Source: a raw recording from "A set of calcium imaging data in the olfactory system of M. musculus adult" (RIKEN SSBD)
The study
In vivo two-photon GCaMP imaging of the adult mouse olfactory system, from sensory neurons to mitral/tufted cells. The collection compares activity during nasal airflow (natural breathing, artificial sniffing or continuous flow) and during odors at several dilutions.

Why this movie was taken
It is one odor trial of many, in a living, tracheotomized mouse with artificial sniffing (one cycle per 0.6 s, inferred). GCaMP3 reports calcium in mitral/tufted cells, inferred to be dendrites in glomeruli; no structure is labelled. Odor: butyric acid 1:100 (inferred from the file label), for 12 s. Onset is not recorded; about 55 s is inferred from signal timing in sampled trials of the series, so the end would be near 67 s. Both panels show the same 457 x 24 µm strip, 0.66 µm per pixel. Top: fluorescence (gray). Bottom: dF/F against the 48-53 s mean, 4 µm blur: black no change, red to yellow to white increase, blue to cyan decrease. Frames are 0.108 s apart, each the mean of 3 scans, covering 48.0-75.9 s of an 81 s recording. No motion or bleaching correction; detector offset not subtracted.

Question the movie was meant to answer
Does calcium in this strip change around the odor period, and if so where, when and in which direction?

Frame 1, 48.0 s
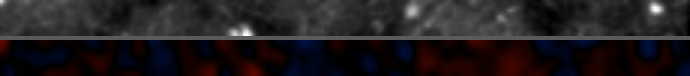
The olfactory bulb is at rest between odors, with its mitral and tufted cells sitting near baseline calcium. Normally, each glomerulus collects axons from sensory neurons sharing one odorant receptor. These axons release glutamate onto the apical dendritic tufts of mitral/tufted cells, while periglomerular and short-axon cells limit that drive. Calcium enters the tufts with depolarization and spikes, so GCaMP3 follows activity with a lag of some hundreds of milliseconds. Because a pump draws air through the nose of this tracheotomized mouse, each artificial sniff can itself drive the sensory neurons, through airflow as well as odor. The trial asks whether butyric acid, expected near 55 s, raises or lowers calcium, and in which glomeruli.

Resting GCaMP3 outlines diffuse patches tens of micrometres wide, probably dendritic neuropil of neighbouring glomeruli separated by darker gaps. The few compact bright spots, roughly 10 µm across, could be juxtaglomerular tufted cell bodies, or indicator-filled or autofluorescent cells; brightness alone does not mean activity. Relative calcium is a weak mosaic of small rises and dips, with a slightly broader faint rise over one patch right of centre. That could be sniff-coupled or spontaneous activity, but one frame cannot separate it from noise.

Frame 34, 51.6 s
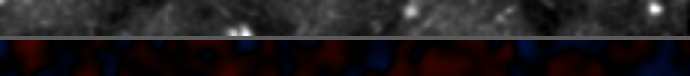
The mitral and tufted cells rest without a sustained calcium change, but several glomeruli already follow the pumped airflow with a small, regular ripple. Calcium swings by about 5% at the right end, 4% in the centre and 3% in the patch right of centre, each with a period of 0.60 s, which matches the inferred sniff. The left-side neuropil shows no such rhythm, only flicker. Sensory neurons can respond to the flow itself, and clean-air inhalation alone modulates a minority of tufted cells in other work (PMC6597857); trace odor in the air is another possible drive.

The three areas do not peak together. The centre leads the patch by about 0.2 s, and the right end follows the patch by about 0.05 s. The bright cells sway by only about 0.1 µm with the rhythm, and a shared movement would not give each glomerulus its own phase, so motion is an unlikely main cause. The faint elevation of the patch at some moments is therefore the crest of this ripple. Baseline is taken from the same period, so averages near zero are expected.

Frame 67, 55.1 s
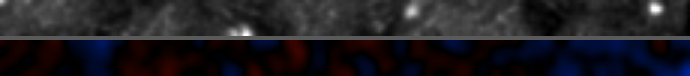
The mitral and tufted cells still show no odor-evoked excitation, and only the airflow-paced ripple continues in the right-end, central and right-of-centre glomeruli. This says little about their sensitivity to butyric acid: the inferred onset is only just reached, and odor transport, receptor transduction and GCaMP3 would all add delay.

The calcium dips in the right-end neuropil near 53.8, 54.5 and 55.0 s are troughs of that ripple, each about 5-7% below the mean and separated by crests of similar size at 54.1 and 54.7 s. Inhibition of these dendrites need not be invoked, because their average does not fall. Each trough probably marks the interval when the airflow-driven input has waned and calcium is being cleared.

The patch right of centre also dips slightly at 54.4-54.5 s and rises again, as its own weaker ripple predicts. The steady rhythm over some twelve cycles makes sniff-locked drive the best reading before odor, with the left-side glomeruli apparently outside it.

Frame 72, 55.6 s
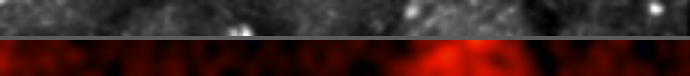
The mitral/tufted dendrites in the patch right of centre begin a strong, coordinated calcium rise, the first clear excitation of the trial. Until 55.4 s they show only their ripple of about 3%; they then rise to 6% at 55.5 s and 23% by 55.6 s. The active neuropil spans about 75-80 µm and stops at the dark gap on its right, as expected if one glomerulus received synchronous glutamate from its sensory axons. It brightens in place and neighbouring cells hold position, so movement is an unlikely cause.

The rise starts from the ripple's low point, just when the next sniff was due to lift this patch, and it is several times larger than any earlier beat. Butyric acid arriving with that sniff is the probable trigger, although the inferred onset itself comes from signal timing and cannot prove it.

The left-end neuropil rises more weakly, and most of the strip lifts by a few percent at 55.6 s, perhaps from weaker input or out-of-focus light. At the right end, the brief low at 55.5 s is another ripple trough rather than inhibition.

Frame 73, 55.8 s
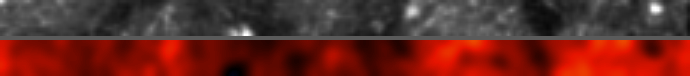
Excitation spreads to more mitral/tufted dendrites, most strongly in the right-end neuropil beyond the dark gap. That tissue was near baseline at 55.6 s, but within about 0.1-0.2 s it rises across roughly 90 µm to 30%, a little above the patch right of centre, which has stopped climbing. The gap between them stays weaker, so these are probably two separately driven glomeruli. In other work, glomeruli differ in onset latency and rise time after one inhalation of the same odor (PMC8059884); receptor affinity and input strength could explain the lag, although GCaMP3 blurs such timing.

Weaker rises at the left end and left of centre suggest a broad input, making an isolated spontaneous burst in one glomerulus less likely. Butyric acid carried by a sniff remains the probable cause: the airflow ripple before it reached only about 5%, and the left side had none. Out-of-focus light may add to the widespread lift. The compact bright cells hold position and change little relative to the neuropil, which argues against sideways movement or uniform brightening.

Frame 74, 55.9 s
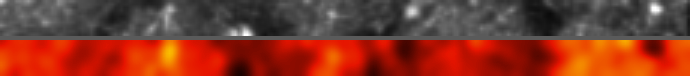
The mitral/tufted dendrites in the left half and centre of the strip now join the response, while the patch that fired first pauses on a plateau. Within about 0.1 s, calcium climbs steeply from the left end to left of centre, reaching about 43% around a thin, brightening process that is probably a dendritic branch, and a separate focus grows near the centre to about 30%. The right-end neuropil keeps rising to 46%. Because the left side and centre gain while the patch right of centre stays at about 24%, light scattered from that patch cannot explain the left-side rise.

The staggered order fits glomeruli with different receptor affinities or input strengths sampling the same sniff, with butyric acid still the probable trigger. The plateau in the early patch could mean that its first volley has ended while calcium is still high, since GCaMP3 usually decays over hundreds of milliseconds; periglomerular inhibition could also cap it. The compact bright cells still change little, which argues against uniform brightening.

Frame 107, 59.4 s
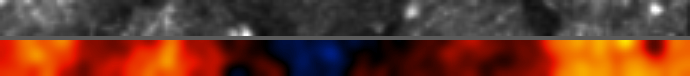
The mitral/tufted dendrites now separate into three response types: sustained excitation, fading excitation, and brief excitation followed by suppression. In the excited areas each sniff adds a separate pulse. The right-end neuropil swings between about 35% and 60% every 0.6 s, and its beats are largest by 57.0 s; the left side peaks near 56.6 s with smaller swings. Both then weaken only slightly, so their sensory drive probably continues. The patch right of centre reaches its highest beat, 53%, at 56.3 s, after which successive beats shrink to about 18% by 58.7 s, perhaps through receptor adaptation or presynaptic inhibition.

The central dendrites lose their brief rise by about 56.8 s and slip below baseline from about 57.4 s, reaching about 6% below, over some 40-50 µm, by 59.4 s. They also lose the airflow ripple they carried before odor. Sensory input to this glomerulus may therefore have stopped; Periglomerular or short-axon inhibition, driven by the active glomeruli, could silence them too. In other work, suppressed mitral/tufted calcium nearly always came with reduced glutamate input (PMC8059884). Persistence across sniffs makes butyric acid a stronger candidate than a spontaneous burst.

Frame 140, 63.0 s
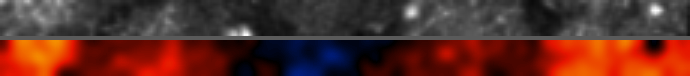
The mitral/tufted dendrites settle into a patterned, slowly adapting response, with each area keeping the direction of change it had by 59.4 s and the excited ones still pulsing with every sniff. Averaged over sniffs, calcium in the right-end neuropil drifts from about 46% to 37%, with beats of about 13% to either side; its high moments near 60.1 and 62.4 s are such crests. The area around the presumed dendritic branch weakens more clearly, from about 46% to 29%, while the left-end neuropil nearly holds. This unequal decline points to adaptation of separate inputs, perhaps receptor desensitization or presynaptic inhibition of sensory axons, more than to uniform bleaching. The patch right of centre pulses by about 5% around a steady mean near 11%, so its early fading has stopped short of baseline.

The central dendrites remain 6-7% below baseline and almost without rhythm, as expected if inhibition or loss of resting drive persists while odor is probably still present. The dip does not deepen much, which argues against cumulative bleaching as its main cause. However, the bright pair of cells left of centre also falls several percent, so a small focus shift could contribute.

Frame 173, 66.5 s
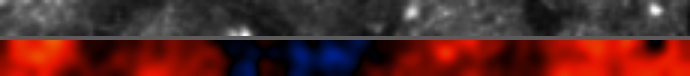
The mitral/tufted dendrites hold the same response map, pulsing with each sniff, probably still under odor, as the inferred end is near 67 s. At the right end calcium crests at about 43-49% and falls to 19-28% in every 0.6 s cycle; its mean, near 34%, hardly changes after 64 s, so sensory drive there is nearly steady. The left-end neuropil and the area around the presumed dendritic branch decline a little more over the interval, from about 42% to 34% and from 29% to 22%. The branch area also beats with the sniff, while the left end does so only weakly. The patch right of centre pulses between about 5% and 16% without fading further. These different depths and trends fit separate inputs with their own drive and adaptation better than a shared loss of signal.

The central dendrites stay about 7% below baseline, almost without a beat, as expected from continued inhibition or loss of resting drive. The bright pair left of centre and the bright right-end cell have also dimmed by a few percent. Slight bleaching or focus drift could therefore add to the central decrease, though the surrounding excitation shows it is not uniform.

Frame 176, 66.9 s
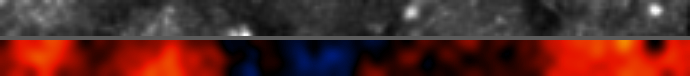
The mitral/tufted dendrites of different glomerular patches change in sequence within one sniff, so each glomerulus has its own phase in the ongoing response. Calcium in the patch right of centre falls steadily from its 66.5 s crest to almost baseline by 66.9 s. Meanwhile the right-end neuropil strengthens at 66.6-66.7 s and then eases, and the area around the presumed dendritic branch climbs last, to a crest at 66.9 s. This repeats the order seen at 55.5-55.9 s, as expected if sensory input reaches each glomerulus, or crosses its threshold, at a characteristic time after inhalation.

Each step takes about 0.2 s, so the branch area crests as the patch is about to start again. The fall in the patch is thus part of its normal beat and does not mark odor end. The central dendrites stay suppressed and the left end nearly holds. Compact cells keep their position, and the opposing changes argue against bleaching or a shared focus shift.

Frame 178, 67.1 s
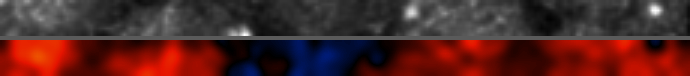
The mitral/tufted dendrites in the patch right of centre are excited again, probably by a new sniff. Their calcium lingers near baseline through 67.0 s, then rises to about 15% across most of the patch within one frame by 67.1 s, about as abruptly as at 55.5-55.6 s though less strongly. The rebound comes roughly 0.6 s after the 66.5 s crest, continuing the rhythm the patch has kept since its first response.

Meanwhile the right-end neuropil weakens mainly by 67.0 s and then levels off at its trough, while the area around the presumed dendritic branch eases slightly. These differing phases argue against a shared focus or brightness change and fit separate glomerular inputs. Sensory drive evidently continues, so odor is probably still present or lingering; airflow may add a little, but the patch's ripple before odor was only about half this size. The left end nearly holds, and the central dendrites stay suppressed, with only their outline shifting.

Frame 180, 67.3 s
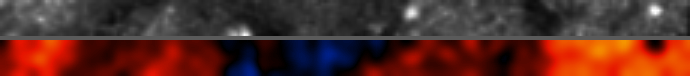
The mitral/tufted dendrites at the right end are strongly re-excited, probably by the same sniff that drove the patch right of centre at 67.1 s. Their calcium climbs across the whole neuropil by 67.2 s and again to about 42% by 67.3 s, stopping sharply at the dark gap, as expected if one glomerulus received a synchronous volley from its sensory axons. The rise trails that patch by roughly 0.15-0.2 s, the lag seen at 55.6-55.8 s, and comes about 0.6 s after the right end's last strengthening. A constant lag at a constant period is what phase-locked sensory drive predicts.

The patch right of centre already eases, and the area around the presumed dendritic branch weakens, so a shared focus or brightness change is unlikely. The bright right-end cell stays near baseline within the active neuropil, so it probably does not share this drive. The left end nearly holds and the central dendrites remain suppressed. Such vigorous drive suggests odor is still present or lingering past its inferred end.

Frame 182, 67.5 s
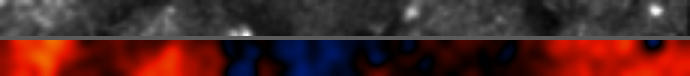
The mitral/tufted dendrites complete another staggered cycle, with excitation passing from the right side to the area around the presumed dendritic branch. That area strengthens at 67.4 s and again at 67.5 s, about 0.6 s after its climb at 66.7-66.9 s. The patch right of centre meanwhile fades almost to baseline, again about 0.6 s after its last low point, and the right-end neuropil eases mainly by 67.5 s. All three areas repeat in the same order, as they have through the odor response, which supports sniff-locked drive with a glomerulus-specific phase. Each fall probably combines the end of that sniff's sensory input, calcium clearance and local inhibition.

The left end nearly holds, and the central suppression widens slightly. The bright cells right of centre and at the right end also dip a little, so a small focus shift may contribute, but it cannot explain the branch area's rise. The rhythm gives no sign yet that odor drive has ended.

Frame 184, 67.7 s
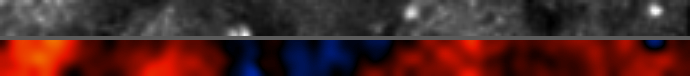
The mitral/tufted dendrites in the patch right of centre begin another excitation, about 0.6 s after their rise at 67.1 s, probably because the next sniff has reached their sensory neurons. Calcium lifts weakly at 67.6 s and then climbs to about 16% across most of the patch by 67.7 s, arriving when the rhythm predicts and at the same height as the last beats.

The right-end neuropil meanwhile declines through both frames, most clearly beside the dark gap, to about 13%, already below its usual trough near 20%. Its sensory volley has ended, leaving calcium clearance, perhaps with local inhibition, to dominate. These opposite changes in neighbouring areas argue against a shared focus shift. The area around the presumed dendritic branch eases slightly, the left end nearly holds, and the central dendrites remain suppressed.

Before its first response this patch already rippled by about 3% with the airflow, so airflow probably contributes; the present beats are about twice as large and sit on a raised mean, so odor probably persists or lingers past its inferred end.

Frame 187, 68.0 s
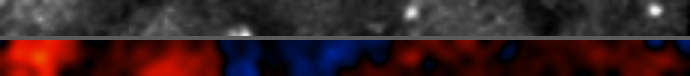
The mitral/tufted dendrites at the right end largely miss their next excitation, the first hint that odor drive to this glomerulus is failing. A strong rise was due about 67.8-67.9 s, roughly 0.6 s after the last, but their calcium only pauses near 11% in a weak, patchy lift, against 42% at the last crest, and by 68.0 s sinks to 7%. With the inferred odor end near 67 s, odor clearing from the nose is a probable cause; adaptation, local inhibition or one weak sniff could also explain a single missed beat. This weakens my earlier reading that odor persists.

The patch right of centre fades steadily to near baseline by 68.0 s, as in its previous cycle, so its fall alone does not mark odor end.

The left end and the area around the presumed dendritic branch ease by about a quarter from their 67.7 s levels but stay clearly raised, and the central dendrites stay suppressed. The much steeper loss at the right end argues against bleaching or uniform dimming. Slow calcium clearance or remaining input could sustain the left side.

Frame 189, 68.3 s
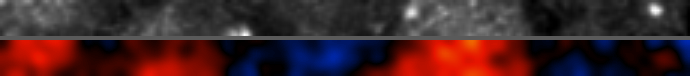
The mitral/tufted dendrites in the patch right of centre fire again on schedule and more strongly, while those at the right end lose their remaining excitation. The patch stays near baseline through 68.1 s. Calcium then jumps to 28% across its whole width by 68.3 s, about 0.6 s after the last rise, and stops at the dark gap. The earlier beats under odor reached only about 16%, so the timing is kept but the gain has changed; such a strong rise shows that the patch is not irreversibly adapted.

Across the gap, calcium falls to baseline and slightly below it in places, although weak dips in such dim tissue may be noise. The split suggests that odor is thinning and the right-end glomerulus, perhaps less sensitive, drops out first. Thinning odor could let the patch's sensory neurons recover from saturation, or weaker lateral inhibition from the right end could strengthen it. The right end usually trails by about 0.2 s, so its next chance is still to come.

The left end eases slightly, the area around the presumed branch nearly holds, and the central dendrites stay suppressed. Opposite changes across the gap argue against bleaching.

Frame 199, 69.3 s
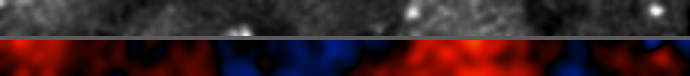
The mitral/tufted dendrites in the patch right of centre respond more strongly as their neighbours lose drive, so the odor response is changing in pattern rather than simply ending. Their calcium stays high at 68.5 s, eases to a low of about 16% near 68.7 s, then surges to 50% by 69.0 s above the previous beat and declines again by 69.3 s. The roughly 0.6 s spacing continues the sniff rhythm, but the low points no longer near baseline, so sniffs may be summing.

The right-end dendrites produce only faint lifts of 5-7% at 68.5 and 69.0-69.1 s, when strong rises were due. That is about the size of their airflow ripple before odor, so they have probably returned to airflow-paced activity with the odor drive gone. Thinning odor could release the patch from lateral or presynaptic inhibition, or let its sensory neurons recover, while the right end loses its input; an airflow contribution to the patch remains possible.

The left end holds until 68.8-69.0 s, then weakens, and the area around the presumed branch fades. The central dendrites stay suppressed, so any release from inhibition is local.

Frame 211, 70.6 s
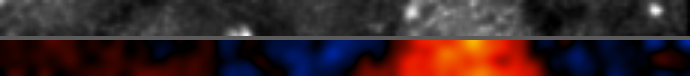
The mitral/tufted dendrites in the patch right of centre are now the main responders, even though odor probably ended about 3 s ago. Their calcium surges to about 56% by 69.5 s, eases to 27% through 70.0 s, surges again by 70.2 s and partly declines before 70.6 s. Every sniff still gives one beat. The low points climb from 16% to about 27% by 69.9 s and then level off, so successive sniffs are probably summing before GCaMP3 and calcium recover.

This patch fired first and faded early, so it may receive especially sensitive sensory neurons. When mouse sensory neurons stay depolarized, their sodium channels can inactivate and new spikes fail (PMC8092659), so thinning odor could let them fire again. Release from local inhibition has been proposed for post-odor excitation of mitral/tufted dendrites (PMC13066794) and would look similar.

The left end sinks to near baseline by 70.6 s after a partial return at 69.8 s, so it has probably lost its drive. The right end keeps only a ripple of a few percent, as before odor. The central dendrites stay suppressed and without their earlier ripple; inhibition from the active patch or continued loss of sensory input could explain this.

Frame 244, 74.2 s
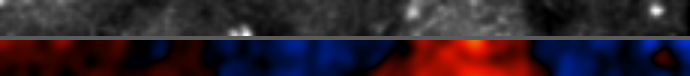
The rebound in the patch right of centre passes its peak and declines slowly, as the mitral/tufted dendrites there probably receive less sensory drive while residual odor clears. Every sniff still produces a full beat: crests ease from about 55% at 70.7 s to 48% at 73.7 s, and low points slip from about 26% to 21%. The highest beats were those of 69.5-70.7 s, and the build-up across sniffs has ended. Low values such as those near 72.3 and 74.2 s are troughs between sniffs, so they do not mark separate losses of drive.

The compact cell at the patch's left border pulses with the patch and dims as it weakens, from roughly 23% above baseline near 71 s to about 10% by 74 s. It may be a juxtaglomerular tufted cell sharing this glomerulus's input, although blur mixes in neighbouring neuropil.

The right-end neuropil settles slightly below baseline, still rippling by about 4% with the sniff, and the central dip persists and broadens. Lateral inhibition or post-odor suppression could lower both averages, but bright cells away from the patch also dim by up to a tenth, so bleaching or focus drift probably contributes. The left end stays just above baseline, so any remaining drive there is weak.

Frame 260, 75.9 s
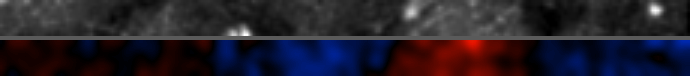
The mitral/tufted dendrites in the patch right of centre still fire with every sniff, about 9 s after the inferred odor end, while their drive slowly declines. Their calcium peaks near 74.4, 74.9 and 75.6 s at about 43, 41 and 36%, with lows near 74.7, 75.4 and 75.9 s at 16, 16 and 11%. Crests and lows fall together, so each volley is weaker and sniffs sum less. Residual odor probably maintains this drive. Relative to the right end's steady ripple, the patch still beats about 0.16 s ahead, as it did under odor, instead of the 0.05 s lead it had before odor, and its beats remain several times larger. Airflow alone is therefore an unlikely explanation.

The compact cell at the patch's left border brightens and dims with these beats, which strengthens the idea that it shares this glomerulus's input, although blur still mixes in neuropil.

The left end fades to near baseline after a weak lift at 74.5 s. The right end ripples by about 3% around a slightly lowered mean, as airflow drive predicts. The central decrease persists at about 8%, with almost no ripple of its own; lost sensory input or lasting inhibition could explain it, and slow bleaching or focus drift probably adds to both averages.

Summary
In the olfactory bulb, sensory axons excite mitral/tufted dendrites within glomeruli while local interneurons restrain them; GCaMP3 reports the resulting calcium with a lag. From 48.0 to 55.4 s there is no sustained change, but the right end, centre and patch right of centre ripple by 3-5% every 0.60 s, each with its own phase, probably driven by the pumped airflow. At 55.5-55.9 s strong excitation begins in the patch right of centre, reaches the right end, and then strengthens on the left side; a brief central rise accompanies it. The patch pauses, peaks at 56.3 s and fades to weak beats. From about 57.4 s the centre lies slightly below baseline and has lost its ripple, while the left side and right end stay active and slowly adapt. Throughout the odor response the patch, the right end and the branch area peak in turn within each sniff. After 67.3 s the right end fails within about one second and returns to its airflow ripple; the left side fades by 70.6 s. The patch instead rebounds from 68.3 s, is highest at 69.5-70.7 s, then declines slowly and still pulses at 75.9 s.

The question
Largely answered. Calcium clearly changes around the presumed odor period. It rises across most of the strip at 55.5-55.9 s, most strongly at the right end and left side (55.9 s). The centre reverses to a lasting small decrease, about 6% by 59.4 s and 8% at 75.9 s. After the inferred odor end, the right end loses excitation (68.0 s), while the patch right of centre becomes more active (68.3-75.9 s). The same pattern appears in three other trials of this odor and strip. The seconds before odor act as an internal airflow control and show only a small ripple, so airflow alone cannot explain the response. Odor onset is still inferred from signal timing, and no odor-free trial was compared. Bleaching or focus drift probably adds to the late decreases, because bright cells away from the patch also dim by up to a tenth, but cannot explain the opposing changes.

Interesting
1. The patch right of centre rebounds as its neighbours fade. Sensory neurons that stay depolarized can stop spiking through sodium-channel inactivation (PMC8092659), so recovery as odor thins is possible; release from inhibition has also been proposed for post-odor excitation (PMC13066794). The rebound is clear and repeats, the mechanism uncertain. Repeat across dilutions with measured odor, imaging sensory axon calcium alongside the dendrites.

2. Odor changes the timing as well as the size of the sniff rhythm. Before odor the patch leads the right end by about 0.05 s; during odor by about 0.16 s, mainly because the patch moves earlier, and it stays early during the rebound. This could carry odor identity, and suggests the rebound is odor-driven. Confidence in the rhythm is high; no sniff signal was recorded and GCaMP3 blurs timing, so a change of response shape could mimic part of the shift. Align many trials to the pump, vary sniff rate and compare with clean air.

3. Central dendrites switch from brief excitation to a small decrease, losing their airflow ripple for the rest of the movie. Lost sensory drive is as likely as inhibition: suppressed mitral/tufted calcium usually accompanies reduced glutamate input (PMC8059884). Loss of the ripple is the firmer finding, since slow dimming may inflate the decrease. Image glutamate release, block GABA receptors locally and correct for focus with a calcium-insensitive marker.

